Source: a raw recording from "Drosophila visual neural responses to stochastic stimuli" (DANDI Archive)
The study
The authors image neurons of the motion-detection circuit in the optic lobe of living fruit flies by two-photon microscopy during visual stimulation. They alter ion channel expression in single cell types to ask how the timing of excitatory and inhibitory inputs relates to the speed tuning of the direction-selective T4 and T5 cells. T4 receives excitation from Mi1 and Tm3 and inhibition from Mi4 and CT1.

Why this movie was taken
It is one recording of many, from a female control fly with no manipulation listed, and was not chosen for what it shows; it may be uneventful. The single panel shows GCaMP6f in Mi1 neurons (grey, brighter when calcium rises; 930 nm excitation). The clip is an excerpt (raw frames 3161-3940 of 10105), 4 averaged per frame: 195 frames, about 0.31 s apart, 0 to 59.69 s. Times assume 13 Hz; the series header says 3 Hz, taken to be an error. Stimulus content and times are not stored, and the scale is not recorded. Frames appear already motion-corrected (possible black margins or jumps), with 1 px smoothing, fixed contrast and 2x enlargement; bleaching is uncorrected. Horizontal stripes or uniform flicker are probably stray stimulus light. Orientation may be rotated or mirrored; no structures are labelled.

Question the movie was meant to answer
Does Mi1 calcium signal change during a visual stimulation session in a control fly, and if so where and when?

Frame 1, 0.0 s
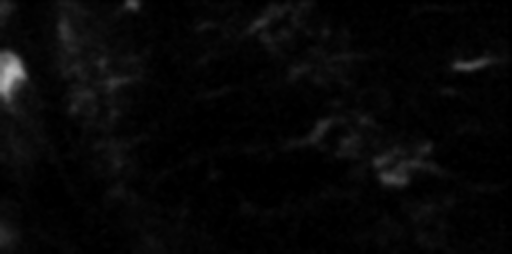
Mi1 neurons carry brightness increments through the fly's ON motion pathway, and in this first frame their calcium signal is mostly low. Each medulla column holds one Mi1. Its cell body lies in the outer cortex, and a thin neurite runs inward, branching in layers M1, M5 and M9-10. From other work, L1 releases less glutamate when light increases, which relieves inhibition through the chloride channel GluClα; GABA acting on Rdl channels also contributes, and Mi1 still responds when GluClα is lost from Mi1 alone (PMC6845231). Mi1 then depolarises, largely with graded signals, calcium enters, and its deep terminals release acetylcholine onto T4 dendrites. That fast excitation, combined with offset GABAergic inhibition from Mi4 and CT1 (PMC5435463), helps make T4 direction-selective. GCaMP6f reports the calcium step, smoothed over a few hundred milliseconds, so the recording tests when and where stimuli drive this input in an unmanipulated fly.

Here, a large, bright, rounded profile at the tissue edge is probably a cell body. Beside it lies a dim band of neurites, and farther away thin processes link faint tufts, probably columnar arbors cut obliquely; their layers cannot be assigned. A few tufts and one short process outshine the rest, but a single frame cannot separate higher calcium from more indicator or better focus, so this serves only as a starting reference.

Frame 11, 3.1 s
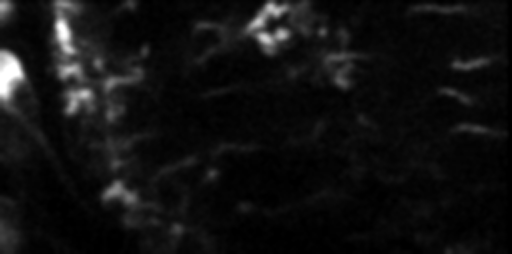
Individual Mi1 cells are changing calcium at different moments, as expected if each column follows the light in its own small patch of visual space. The deep tuft that was bright at the start persists to 0.9 s and has largely faded by 1.5 s, so its brightness was mostly raised calcium, not just extra indicator; that settles part of the earlier ambiguity.

Clumps in the middle of the neighbouring band, probably arbors of adjacent columns, flash at 1.8 s and are already falling when others nearer the cell body rise sharply between 2.2 and 2.5 s. The probable cell body brightens by 2.2 s, and its thin neurite stands out. By 3.1 s a lobed cluster at one end of the deeper row of tufts has lit up, the forked process beside it already visible at 2.5 s, along with another arbor farther along the band and further short, parallel processes.

Depolarisation opening voltage-gated calcium channels probably drives these rises. Opposite changes at fixed positions argue against a simple focus shift or stray light, but without stimulus times the visual trigger remains a guess.

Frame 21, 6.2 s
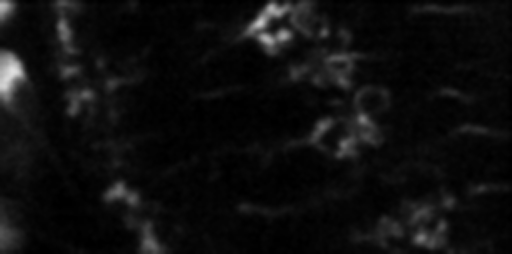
Activity is now spreading to further Mi1 columns, each keeping its own time course. By 3.7 s, the broad arbor next to the bright end cluster has filled in and more farther along the row have lit up. One of these fades with its neurite after 4.0 s and is nearly gone by 5.5 s, while the end cluster stays bright throughout. A more distant arbor appears by 4.6 s and strengthens by 6.2 s, when another arbor and its process abruptly light up between columns already active. The order runs roughly along the row, but this late arrival argues against one clean sweep.

In the outer band, several arbors decline gradually from 3.7 s and its brightest clump drops after 5.5 s, while another rises by 4.6 s. The cell body dims more slowly, probably because its large volume clears calcium slowly.

Processes continue beyond the row, so the outer band may be M1, the row M5, and those processes axons heading to M9-10. Local light changes could explain the staggered rises, but their timing is unknown.

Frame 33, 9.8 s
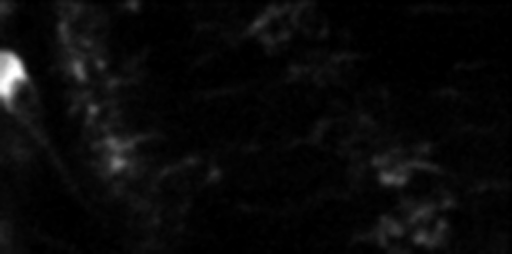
Several Mi1 columns are switching off while others switch on, so active columns keep changing places. One group, including the row arbors between the end cluster and the forked tuft and the outer-band clumps, dims by 6.8 s and is largely dark by 7.4 s. Another arbor farther along the row appears at 6.8 s and fills in by 7.4 s.

The end cluster, lit since about 3 s, and the forked arbor hold their calcium to 8.6 s, then both drop sharply by 9.2 s and are faint by 9.8 s, while the two farthest arbors stay lit. The fall is near-exponential over about half a second, close to GCaMP6f's own decay, so calcium entry probably stopped abruptly, perhaps as local light fell and L1's glutamate again inhibited these cells. Indicator decay cannot explain the long plateau, which suggests sustained or repeated drive.

By 9.8 s, different outer-band clumps rise. The cell body had jumped at 9.5 s together with its neurite, a faint looped arbor just deep to the band and a spot beside it. They probably belong to one Mi1, although no bright row arbor joins them.

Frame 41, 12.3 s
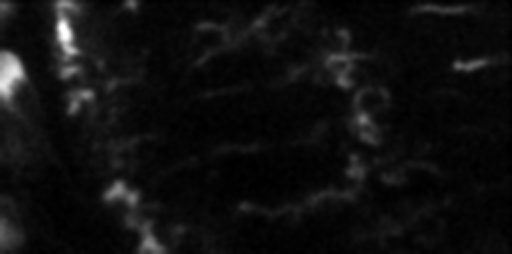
A new set of Mi1 columns takes over as the old ones switch off. The outer-band clumps that were rising at 9.8 s peak near 10.2 s and fall by 10.8 s, a brief response unlike the earlier plateaus. The farthest arbor fades between 11.4 and 12.0 s, and its neighbour dims by 12.3 s.

Meanwhile a process beyond the row has lit up by 10.8 s and a second by 11.4 s. One row arbor rises at 11.1 s, together with the long process leading to it, so calcium probably rises in both axon and arbor of a single cell. The next arbors follow at 11.4 and 12.0 s. In the outer band, one end brightens from 11.4 s, the opposite end abruptly by 12.0 s, and clumps between them by 12.3 s.

The row's order would fit light change crossing neighbouring columns, but the outer band does not repeat it; independent local light changes are an alternative. The spot and looped arbor that lit with the cell body at 9.5 s are dark again within about a second, yet the cell body dims slowly throughout. If they are one cell, its arbor clears calcium faster than its large cell body.

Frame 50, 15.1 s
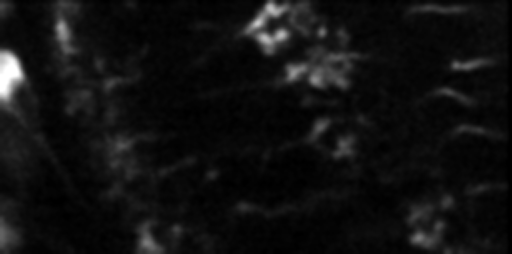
Mi1 columns keep handing activity on. The row arbors lit at 12.3 s, including the one with the long process, decline through 13.5 s and are nearly dark by 14.2 s. The broad arbor next to the end cluster fills in between 12.3 and 12.9 s and then holds. The end cluster itself jumps between 14.2 and 14.8 s, its second response after the one that ended near 9 s. Another arbor with its process lights by 15.1 s, breaking that order, and so does the cluster at the far end of the row.

Beyond the row, probable axons next to the two already lit switch on in sequence, at about 12.8 s, 13.2 s and 14.8 s, and stay lit. This series runs opposite to the main order along the row. A single light edge crossing straight columns would not easily produce both, so the plane may cut different cells at each depth, or the light changes are independent.

The outer band fades gradually. The cell body brightens as the end cluster jumps, but so do its neurite and the spot and looped arbor deep to the band, which are its more likely partners.

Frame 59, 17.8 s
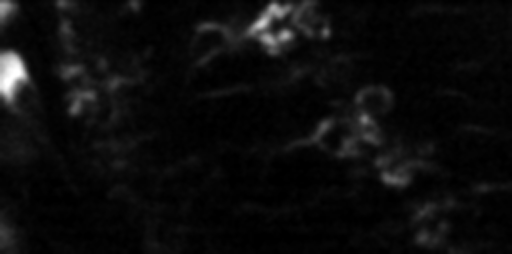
Mi1 activity moves farther along the row, while columns behind it switch off. The broad arbor, lit since 12.9 s, declines from 16.0 s and is nearly dark by 16.9 s, but the end cluster that jumped before 15.1 s keeps its plateau. The arbor with its process also holds. Beside it, a ring-like arbor and a lobed tuft light up between 17.2 and 17.8 s, as the far-end cluster dims.

The probable axons beyond the row shut off unevenly: two fall between 16.6 and 16.9 s and others by 17.8 s, while the last stays lit. Differing local light histories would explain this.

In the outer band, the middle clumps flash at 15.4 s and fade within about 1 s. Two clumps nearer the cell body then rise at 16.6 s, peak at 16.9 s and fade by 17.8 s, again brief responses. A forked process beside the end cluster lights at 16.9 s and persists; it may belong to another cell.

The cell body rises again at 16.9-17.2 s with its neurite, spot and looped arbor. Because only these parts change together while neighbouring arbors stay steady, calcium entry throughout one cell explains this better than a depth shift.

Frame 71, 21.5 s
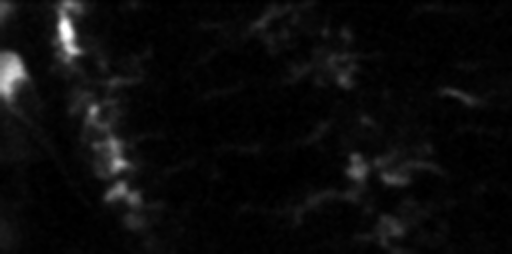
Mi1 activity passes through a near-lull, then a new set of columns switches on. The end cluster holds until 19.1 s and drops sharply by 19.7 s, ending a plateau of about 5 s, a little shorter than its own first one, so sustained drive may have stopped abruptly. The forked process beside it had faded by 19.1 s, before the cluster fell, which supports its belonging to another cell. The forked arbor fades too, before the process leading to it, and the ring-like arbor follows, leaving only the lobed tuft clearly lit in the row at 20.3 s.

One outer-band end begins to rise at 20.3 s, the opposite end jumps by 20.9 s, and clumps between them follow by 21.5 s, an ends-then-middle order resembling that near 12 s. A distant arbor lights by 20.9 s; a tuft beside the lobed one, an arbor near the former end cluster and a probable axon beyond the row follow by 21.5 s.

This clustering would fit a shared stimulus change, although its timing is unknown. The cell body dims gradually through these rises, so slow clearance, rather than new entry, probably dominates there.

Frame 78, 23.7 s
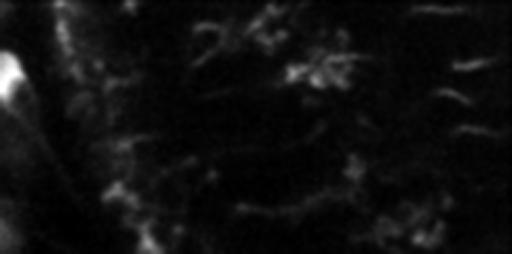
A new set of Mi1 columns comes on together while the middle of the outer band shuts off, so the layers remain out of step. In the row, a tuft strengthens from 21.8 s, and the lobe beside it jumps between 22.2 and 22.8 s. A neighbouring forked process lights by 23.1 s, its adjacent arbor by 23.7 s. Two arbors toward the other end fade, one nearly gone by 22.8 s, before a neighbouring one rises at 23.7 s.

Beyond the row, three more probable axons join the one already lit, near 22, 23.1 and 23.7 s. The last lies between axons already active, so this set lacks the neat order seen near 13-15 s and fits independent local drive better than one moving edge.

The outer band's middle clumps fall by 22.2 s, a brief response again, and its brightest end drops after 23.1 s as the opposite end rises. The cell body jumps at 22.5 s, and its neurite and the spot deep to the band jump with it, again as expected for calcium rising throughout one cell. A second rounded profile brightens too, but more gradually, so it is probably a different cell.

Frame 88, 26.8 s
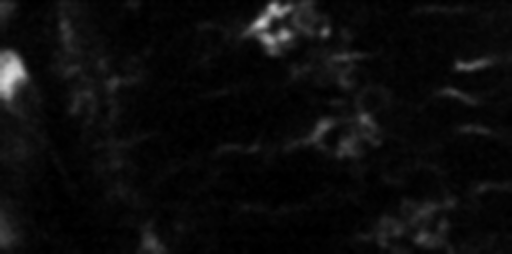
Mi1 activity concentrates in the end cluster and the middle of the row as the columns that led at 23.7 s switch off. The end cluster, beside the forked process, jumps by 24.0 s and holds its calcium to 26.8 s, its third response, while the forked process fades by 25.8 s, so the two probably belong to different cells. A ring-like arbor and a lobe appear mid-row at 24.3 s; the neighbouring arbor and its process follow by 24.6 s. A further arbor lights right beside the end cluster only at 26.2 s.

The paired tuft and lobe lose most of their signal by 25.8 s. The long process nearer the far end fades over the same period as its tuft, as expected if calcium falls throughout one cell.

Beyond the row, three probable axons stay lit while another fades and a new one slowly appears. The outer band sinks to near its low level apart from one end, which dims last, and the cell body dims modestly. These unequal changes again fit column-specific drive, but different cells cut at each depth could explain why the layers differ.

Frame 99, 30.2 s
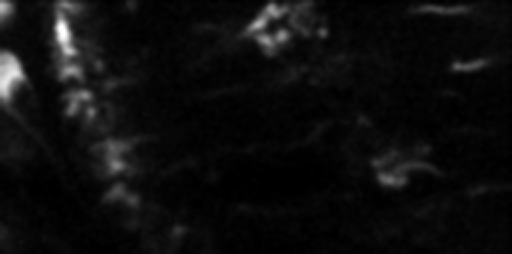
Mi1 activity switches from a fading set of row arbors to a strong response across the outer band, which had been near its lowest level. The mid-row ring-like arbor and the far-end arbor decline from 27.4 s and are nearly dark by 28.9 s. By then a lobed arbor between them has lit, together with a curved process on its deeper side, so calcium probably rises in both arbor and axon of one cell. The brightest arbor dims only modestly after nearly 6 s, another long plateau.

In the outer band, two inner clumps rise by 28.9 s, the near end jumps by 29.5 s, and clumps toward the opposite end follow by 30.2 s. This order differs from the earlier ends-then-middle pattern, so that sequence is not fixed.

The cell body brightens by 29.5 s with its neurite and the second rounded profile. Steady neighbouring arbors argue against a large depth shift, though a small one remains possible. Beyond the row, two probable axons fade, one persists and another lights by 30.2 s, again fitting column-specific drive.

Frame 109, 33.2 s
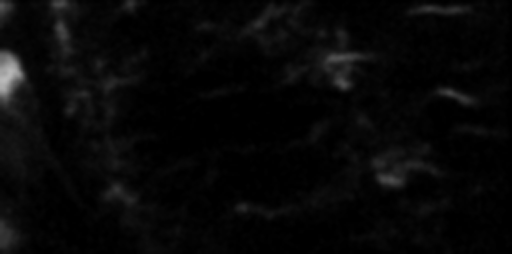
Mi1 activity drains from the outer band, and the row's long-lit arbor switches off as different columns take over. In the outer band, the middle clumps fade between 31.1 and 32.3 s. The near end holds until 32.3 s and the opposite end until 32.6 s; both then drop sharply. These ends stay lit for 2-3 s, so outer-band responses are not always as brief as earlier ones suggested.

The bright row arbor falls between 31.1 and 31.7 s, ending a plateau of about 7 s, probably because sustained drive stopped. Its neighbouring forked process, lit at 30.8 s, outlasts that fall before fading by 32.3 s, which further supports its belonging to another cell. A different arbor with a short process appears by 32.3 s and strengthens, while the lobed arbor and its curved process dim only slightly. Near the far end, a long process brightens by 31.7 s and persists.

Beyond the row, one probable axon dims by 32.3 s and its neighbour is clearly lit by 33.2 s. The cell body declines more slowly than the outer band, again consistent with slow somatic clearance.

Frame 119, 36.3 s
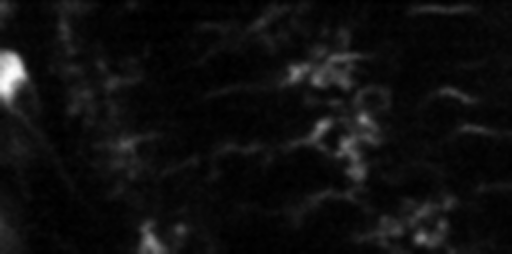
Mi1 activity passes through a brief lull, then much of the row switches on within about a second. The lobed arbor and its curved process fall sharply by 33.8 s, ending together as expected for one cell. Between 34.2 and 34.8 s a ring-like arbor and the lobe beside it jump, an already lit arbor gains a bright neighbour, and one end of the outer band lights up. By 35.4 s the forked arbor, the tuft beside it and a far-end cluster have followed.

The forked arbor and its long process strengthen together to 36.3 s, so calcium probably rises through axon and arbor of one cell. Two probable axons beyond the row stay lit, which argues against a depth shift.

Such clustered onsets would fit a shared light increase reaching several columns with small delays, although the trigger is unknown. The outer band's middle rises only by 36.3 s, with the opposite end still dim, so its order varies again. The cell body brightens from 35.4 s with its neurite, later than the first arbors.

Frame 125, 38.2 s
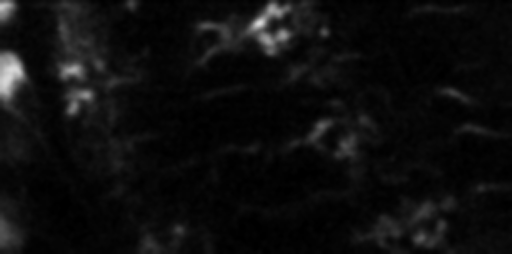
The row's co-activated Mi1 columns now switch off, while calcium rises abruptly in a different column at one end of the row. The mid-row tuft and the process on its deeper side decline from 36.9 s and are almost dark by 38.2 s. The ring-like arbor and its lobe fade over the same period, but the forked arbor, its long process and the far-end cluster dim only modestly, so similar onset times did not mean similar durations.

The end cluster jumps between 36.9 and 37.2 s and holds. The forked process beside it rose earlier, by 36.6 s, whereas near 17 s it followed the cluster. This reversed order further supports separate cells, probably driven by neighbouring patches of light.

In the outer band, two inner clumps rise by 36.6 s and persist, while the opposite bright end drops after 37.5 s. The cell body dims slightly as the second rounded profile brightens. They may be different cells, but a small shift in the plane could contribute.

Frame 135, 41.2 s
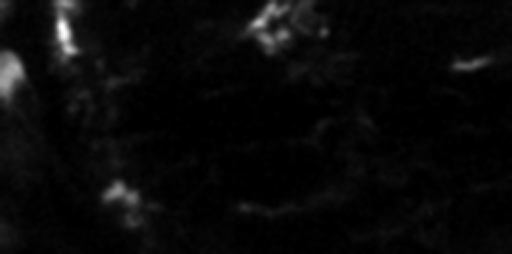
Most Mi1 columns active at 38.2 s have now switched off, and after a brief lull calcium rises in a few separate places. The forked arbor holds to 39.1 s and falls sharply by 39.7 s, after its long process has already dimmed, perhaps because a thin neurite clears calcium faster than a dense arbor. The far-end cluster declines more gradually and is nearly gone by 40.3 s. The end cluster stays lit, about 4 s into its plateau, while the forked process beside it fades by 39.1 s, again fitting separate cells.

In the outer band, the inner clumps fade by 39.1 s. The near end then jumps between 39.7 and 40.3 s and holds, and a clump toward the opposite end rises from 40.6 s. The cell body keeps dimming through both rises, so it shows no sign of sharing this input.

Near the far end, a long process brightens by 40.3 s without a lit arbor, so its terminals probably lie outside the plane. Beyond the row, one probable axon lights by 41.2 s as earlier ones fade, consistent with local drive.

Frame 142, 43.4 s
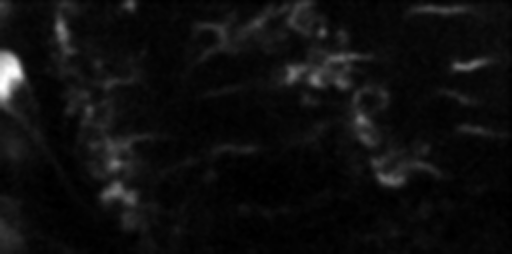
Mi1 activity ends its lull as one long-lit column shuts off and several others switch on within about a second. The end cluster fades from 41.5 s and is faint by 42.5 s, after a plateau of 4-5 s. The forked process beside it lights only by 43.4 s, again fitting separate cells.

In the row, two separated arbors appear by 42.5 s, and the ring-like arbor and lobe between them follow by 43.1 s; an adjacent tuft brightens abruptly by 43.4 s. This order argues against one edge sweeping along the row; a shared light increase with local delays remains a guess. Probable axons beyond the row join at 42.5 and 43.4 s.

The outer band's middle clumps rise by 42.5 s and fade after 42.8 s, as its near end also falls. The cell body and neurite brighten sharply by 42.5 s while a clump and an axon stay steady, favouring real calcium entry over a depth shift. The cell body stays bright as the clumps fade, consistent with slow somatic clearance.

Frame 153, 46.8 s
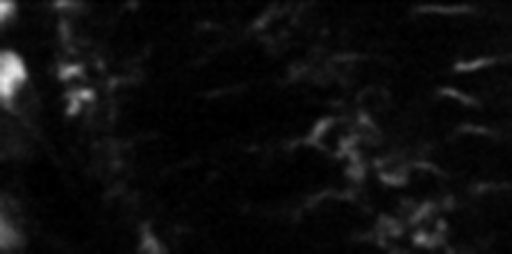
Mi1 activity moves along the row, as calcium rises almost together in separate mid-row and outer-band columns while earlier ones switch off. Between 44.0 and 44.6 s, a mid-row arbor and the process joining it light together, as expected for axon and arbor of one cell. A second process nearby follows the same course. In the outer band, two clumps nearest the cell body and another at the opposite end jump over the same interval. The near pair is still lit at 46.8 s, after more than 2 s, while the opposite clump fades.

The broad row arbor and the forked process decline from about 45 s and are faint by 46.8 s, and the ring-like arbor dims. A cluster toward the other end of the row appears only at 46.2 s. This order fits local drive with different delays better than one uniform light step, though the stimulus remains unknown.

Two other rounded profiles, probably cell bodies, brighten at 44.6 s. Steady axons beyond the row argue against a large depth shift, but a small one could contribute.

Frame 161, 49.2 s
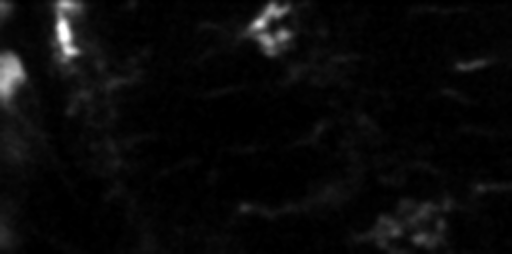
Mi1 activity leaves the middle of the row and continues at both ends, so separate columns are again being switched on and off independently. The cluster at one end jumps from a faint outline to bright between 47.1 and 47.7 s and holds its calcium to 49.2 s, which suggests sustained drive. Mid-row arbors, including the ring-like one and the arbor with its process, fade from 47.7 s and are nearly dark by 48.9 s, while the cluster at the opposite end changes little.

In the outer band, the pair nearest the cell body falls sharply by 47.7 s, about 3 s after its onset. The adjacent end then jumps between 48.3 and 48.9 s and strengthens further. The cell body keeps dimming through that rise, so it probably belongs to another cell or is clearing calcium slowly.

A long process brightens from 48.9 s without a bright arbor, perhaps because its terminals lie outside the plane. Beyond the row, several probable axons fade while two remain visible, as expected if local light histories differ.

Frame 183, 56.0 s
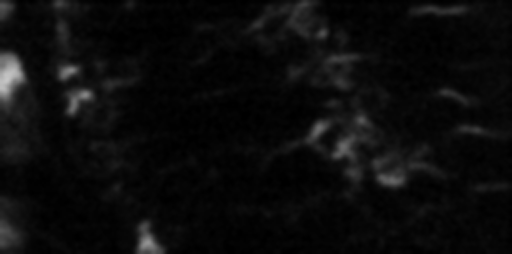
Mi1 activity passes from one end of the row toward the other, as each column switches off and others farther along switch on. The far-end cluster fades first, part by 50.8 s and the rest by 52.0 s. The opposite end cluster holds past 51.4 s and is mostly dark by 52.6 s, a plateau of about 5 s, just as the broad arbor next along lights up. A ring-like arbor and lobe farther on appear by 53.8 s. By 56.0 s the broad arbor has faded, while the lobed arbor and then the forked arbor with its process have risen, at 55.1 and 55.7 s. Probable axons beyond the row light in the same direction, at 52.6 s and then two by 53.8 s, unlike the opposed orders near 13-15 s. This would fit a light change crossing neighbouring columns, but without stimulus times it remains a guess.

The outer band's near end drops by 51.4 s as its middle clumps flash. A clump toward the opposite end follows, lit from about 51.7 to 54.5 s, and new clumps appear by 56.0 s. The cell body jumps at 50.8 s with its neurite, spot and looped arbor, which then fade while it dims slowly, again consistent with slow somatic clearance.

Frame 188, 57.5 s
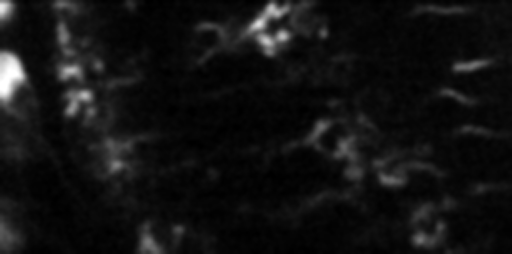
Mi1 activity now appears at both ends of the row, so the apparent progress along it at 56.0 s does not continue as one clean sweep. The far-end cluster lights by 56.9 s and fills in by 57.2 s, extending the earlier order. The opposite end cluster, silent since about 52.6 s, relights at 57.2 s and brightens strongly by 57.5 s. The forked process beside it rises at the same time; their earlier mismatches still favour separate cells, here probably driven together.

Mid-row arbors mostly hold, dimming slightly by 57.5 s. Beyond the row, a probable axon jumps at 56.9 s, out of sequence behind axons already lit, again fitting local drive.

The outer band's lit pair stays steady until new clumps appear beside it and farther along at 57.5 s. The cell body brightens by 56.6 s, about a second before them, and stays bright. Its neurite and the spot and looped arbor deep to the band brighten in the same frame, as in its earlier responses, so this is probably calcium entry throughout a separate Mi1.

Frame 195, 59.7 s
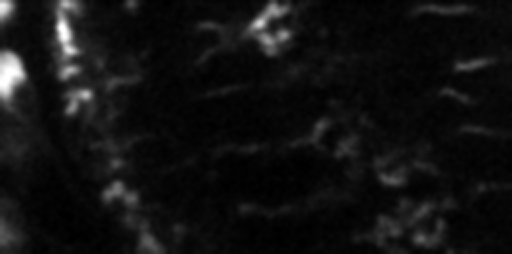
Mi1 activity spreads into further outer-band columns while the middle of the row fades, so the recording ends with calcium still being redistributed among columns. In the outer band, the near end jumps between 57.5 and 57.8 s and stays bright to 59.7 s, while a clump toward the opposite end appears by 58.5 s and also holds. Clumps between them peak at 57.8 s, dip, rise again at 58.8 s and are fading by 59.7 s, so their drive is repeated but still brief.

Beside the far-end cluster, another arbor lights by 58.2 s and persists. An arbor beside the end cluster and the ring-like arbor fade by 58.8 s, and the forked arbor dims by 59.7 s, yet the long process leading to it becomes clearer from 58.5 s. That mismatch weakens the idea that neurites simply clear calcium first; this process may belong to another cell. The end cluster dims only modestly, and the axons beyond the row largely hold.

Over this minute, Mi1 calcium clearly changed column by column, and most columns lit five or six times, about 10 s apart. Local light changes relayed through L1 probably drive this, but without stimulus times neither the trigger nor spontaneous contributions can be settled.

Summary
Each medulla column's Mi1 carries light increments to T4. From other work, brightening reduces L1's glutamate release, which relieves GluClα-mediated inhibition, with GABA acting through Rdl as a parallel route (PMC6845231). Mi1 depolarises, admits calcium and releases acetylcholine onto T4 dendrites. GCaMP6f reports the calcium step, with a lag.

Here Mi1 calcium is mostly low at 0 s, then rises and falls in separate columns throughout. Row arbors hold plateaus of about 2-8 s and then drop quickly. The outer band's ends hold about 3-4 s, but its middle clumps flash for only 1-2 s. Most row arbors and probable axons light five or six times, roughly every 10 s. Averaged over these rounds, activity passes from the broad arbor toward the far end of the row within about 3 s, and four of the five axons follow a similar order; the end cluster does not fit it. Near-lulls fall around 20, 34 and 41 s. The cell body brightens about every 7 s together with its neurite and a faint looped arbor just deep to the outer band, probably one cell, and dims more slowly than that arbor. Local light changes probably drive all this, but spontaneous activity cannot be excluded.

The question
The movie shows clearly that Mi1 calcium changes, but only partly explains why. Separate arbors, probable axons, the outer band and the cell body rise and fall from the first seconds to 59.7 s. The end cluster is faint at 0 s, lit at 15.1 and 30.2 s, dim at 43.4 s and lit again at 59.7 s. The outer band is bright at 30.2 and 59.7 s but weak at 0 s. Opposite changes at fixed positions rule out uniform stray light or bleaching as the main cause, though small depth shifts may affect some processes. Without stimulus times, no change can be tied to a stimulus, and the layers remain unassigned.

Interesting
1. Activity recurs about every 10 s. The end cluster switches on at about 3.1, 14.8, 24.0, 37.2, 47.7 and 57.2 s, and one axon at 3.1, 13.2, 23.1, 33.5, 43.4 and 53.8 s. A similar rhythm, near 10 s, appears in another recording from this fly and in two other control flies, though weaker than slow drift in one. A shared stimulus feature is therefore more likely than chance, but it is not proven. Aligning the whole recording to the stimulus, and recording in darkness, would test this.

2. Row plateaus last several seconds with little initial peak. In other work, Mi1's response to a 5 s full-field flash peaks, then decays within 2 s to a plateau (PMC6845231), so sustained light could produce the long phase. Repeated brightening or slow calcium clearance could contribute. Single steps and flicker, imaged with faster calcium and voltage indicators, would separate these.

3. The outer band and row often differ in order and duration. Probably the plane cuts different cells at each depth; compartment-specific calcium handling within a Mi1 is a more speculative alternative. The one cell followed from cell body to arbor does differ by compartment: a spot on its arbor fades within about half a second, its cell body over several. Sparse labelling with volumetric imaging, following one cell through all its layers, would decide.

